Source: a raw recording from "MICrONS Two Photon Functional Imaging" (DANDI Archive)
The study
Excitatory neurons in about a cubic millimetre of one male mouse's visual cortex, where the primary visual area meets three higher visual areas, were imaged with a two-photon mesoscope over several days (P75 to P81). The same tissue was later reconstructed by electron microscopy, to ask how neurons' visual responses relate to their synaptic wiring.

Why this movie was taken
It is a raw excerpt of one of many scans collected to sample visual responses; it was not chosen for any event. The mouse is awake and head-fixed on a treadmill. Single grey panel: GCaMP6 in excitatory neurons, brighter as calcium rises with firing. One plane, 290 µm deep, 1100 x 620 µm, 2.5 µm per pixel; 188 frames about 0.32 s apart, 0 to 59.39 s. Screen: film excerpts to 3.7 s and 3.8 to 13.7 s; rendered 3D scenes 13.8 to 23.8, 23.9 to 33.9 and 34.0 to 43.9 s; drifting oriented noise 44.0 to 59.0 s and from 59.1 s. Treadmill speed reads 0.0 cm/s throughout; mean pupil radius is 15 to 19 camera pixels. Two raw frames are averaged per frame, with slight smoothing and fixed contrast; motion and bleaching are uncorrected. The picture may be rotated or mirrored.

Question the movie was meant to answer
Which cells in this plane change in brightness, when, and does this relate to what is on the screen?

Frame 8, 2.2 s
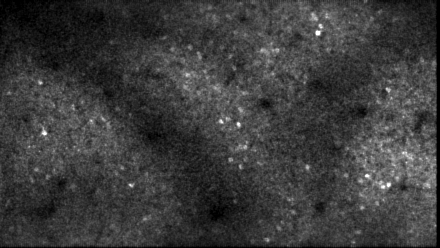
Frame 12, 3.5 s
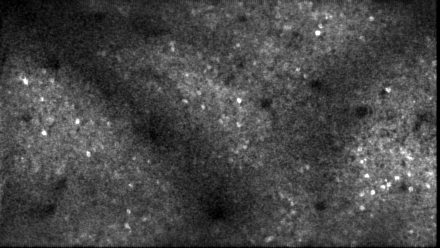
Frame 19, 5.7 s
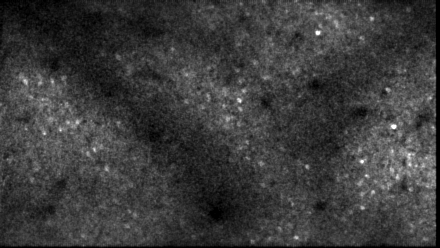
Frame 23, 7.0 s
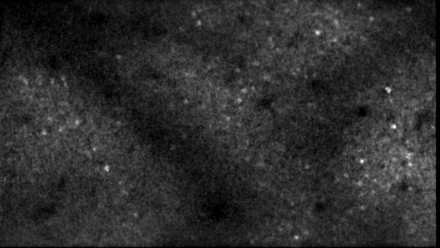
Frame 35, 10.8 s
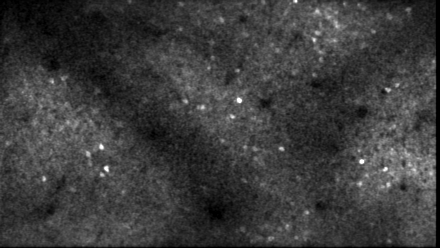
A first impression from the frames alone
A perivascular neuron or doublet confined to the film era. It brightens by 1.6-2.2 s and is visible in every close-up frame shown through 13.3 s, spanning both clips and the population low near 7.5 s. It dims by 15.2-15.6 s, after the switch to the rendered scene at 13.8 s, and is not recognisable in later frames, even when the flank surges near 23 s or neuropil peaks near 27.6, 32.4 and 47.6 s. The notes describe its rebound but not this restriction to film. It is one of the best single-cell candidates for image-type dependence, and both lobes brighten together. Inference: it may prefer natural-film statistics, or this may be one long spontaneous bout that happened to end near the switch.

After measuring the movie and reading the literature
Vessel-side neuron's long bout is not film-only
One nerve cell beside a small blood vessel stayed bright for about 14 seconds, mostly while film clips played, but it lit up again, more weakly, during one computer-rendered scene and one noise pattern, so it is not confined to film.

What cannot be tested comes first. Each clip is seen once in this 59 s excerpt, so neither the cause of the bout nor a preference for film as a class can be established. What follows concerns one cell.

A small neuron against a dark vessel shows the largest brightness difference between the film period and the rest. Its background-subtracted signal is flat for five frames, rises at 1.6 s, steps up at 3.5 s, sags, steps up at 6.7 s and stays high until 14.3 s. It measures about 13 by 10 µm and its lobes move together, which fits a single cell. Averaging two raw frames and slight smoothing cannot create a 14 s glow; sideways motion is at most 0.3 pixel. Excerpting does matter: a minute holding two adjacent film clips at its start makes one early bout look like film preference.

Confinement to film fails. The same pixels brighten at 31.8 s, in one of three rendered clips, to 27-45% of the film plateau, and near 45 s, in noise, to about 25%. Both events survive background subtraction from any side of the cell. They are weaker and shorter than the film bout, and at 31.8 s neighbours light up too, so a graded preference is not excluded.

The bout began mid-clip, held about half a second past the switch and then decayed with a time constant of 2.0 s, at the fast end for this field.

Chance overlap is sufficient but not proven. Sliding the cell's own trace gives an equal or better film match in 4.8-8.0% of shifts, for a cell that ranks first of 473. The field holds fewer strongly film-correlated cells than shifting predicts (25 against about 42). Running against this, one other movie has an excess (59 against 18), but the mouse started running in it. Bouts of 12 s or more occur in 33 of 2232 bright regions across six movies: 5 mostly in film, 12 in rendered scenes, 13 in sports video, 3 in noise. In this plane they number 2, 6, 0 and 2.

The best explanation is one long bout from clip content or ongoing activity. The nearest paper opened, PMC10619982, reports movie fields of 0.02 to 20 s across brain regions, though V1's median is 0.16 s; PMC8397750 reports shorter episodic V1 responses. The source paper's repeated clips could decide the matter, but the passages read report no such comparison. Nothing new is left beyond one more long bout. The vessel's role is untested; only adjacency is seen.

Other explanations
Percentages are judgements, not measurements.

(1) Preference for natural-film statistics as a class: about 5%. For: strongest film contrast in the field, active in two clips, later events only 25-45% of plateau. Against: active in 1 of 3 rendered clips and in noise; silent for the first 1.6 s of the excerpt, inside film; weak shift test. Missing test: repeated clips.

(2) Response to particular content of these clips: about 50%, part of the best explanation. For: stepwise re-rises at 3.5 and 6.7 s; distant ROIs such as (185,101) share the bout, r = 0.84. Against: shared activity could equally be ongoing activity. Missing test: repeated clips.

(3) Spontaneous or state-linked bout: about 40%, part of the best explanation. For: mid-clip onset during a general rise (population mean 1.00 to 2.08, frames 5-13). Against: r = -0.26 with the mean of other ROIs over the movie; treadmill zero and pupil steady at 16-19 px. Missing test: repeats and the screen-off period.

(4) Artefact: under 3%. Against: shifts 0.3 px or less, neuropil subtracted, glow limited to one soma. Axial motion was not measured, but would have to act on one cell for 14 s.

(5) Doublet: about 10%. Size and co-variation favour one soma; untested without EM.

(6) A role for the vessel: untested; only adjacency is seen.

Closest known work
Nearest: PMC10619982 (opened, passages). 97% of thalamo-cortical visual neurons are movie-tuned, with movie fields of 0.02 to 20 s across regions. Same: long elevated firing during a movie in head-fixed mice. Differs: spikes, one movie, many repeats; the V1 median is only 0.16 s, so 14 s would be extreme for V1, and calcium lengthens it. Left as new: nothing beyond one more long bout in one cell, without repeats.

PMC8397750 (opened, passages): V1 excitatory neurons answer a repeated natural movie in sparse episodes, median about 0.66 s. Same: calcium imaging, awake mice. Differs: repeats; much shorter episodes.

PMC11981942 (opened, passages): model trained on natural video, predicting new stimulus domains, applied to the MICrONS mouse. No film-only cell in the passages read.

PMC11981939 (opened): source paper.

PMC7018721 and PMC8397766 (search listing only, not opened): sparse natural-image responses; drift of natural-movie responses.

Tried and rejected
Same site in other sessions: vessel patterns align with rec_15988237 (310 µm, shift about 5, -22 px) and rec_15988223 (220 µm). In 237 a soma beside the matching vessel brightens at frames 184-188 (about 58-59 s, end of a rendered scene). Depth and shape differ, so identity is not claimed and it is not counted.

Bouts ending near switches: weak. Main movie, 0.37 of 176 bouts of 5 s or longer end within 3.5 s of a switch against 0.29 by shift, p = 0.13; rec_15988237 gives 0.51 against 0.28, p = 0.048, one of five movies and uncorrected. An earlier count, 16 of 32 long bouts in the main movie ending within 2.5 s after a switch, points towards clip-locked ends but had no shift null.

Clip-identity variance: nan for the main movie and 237 because a segment was empty; ignored. In 222, 235 and 223, 4.8%, 8.8% and 9.6% of the first 250 ROIs pass p < 0.05, little above chance.

Film excess elsewhere: 222 had 9 ROIs against 29 expected, 235 27 against 22, 223 59 against 18. 230 gave only 20 ROIs and was not tested.

Definitions of a long bout differ between; the counts used are from a check.

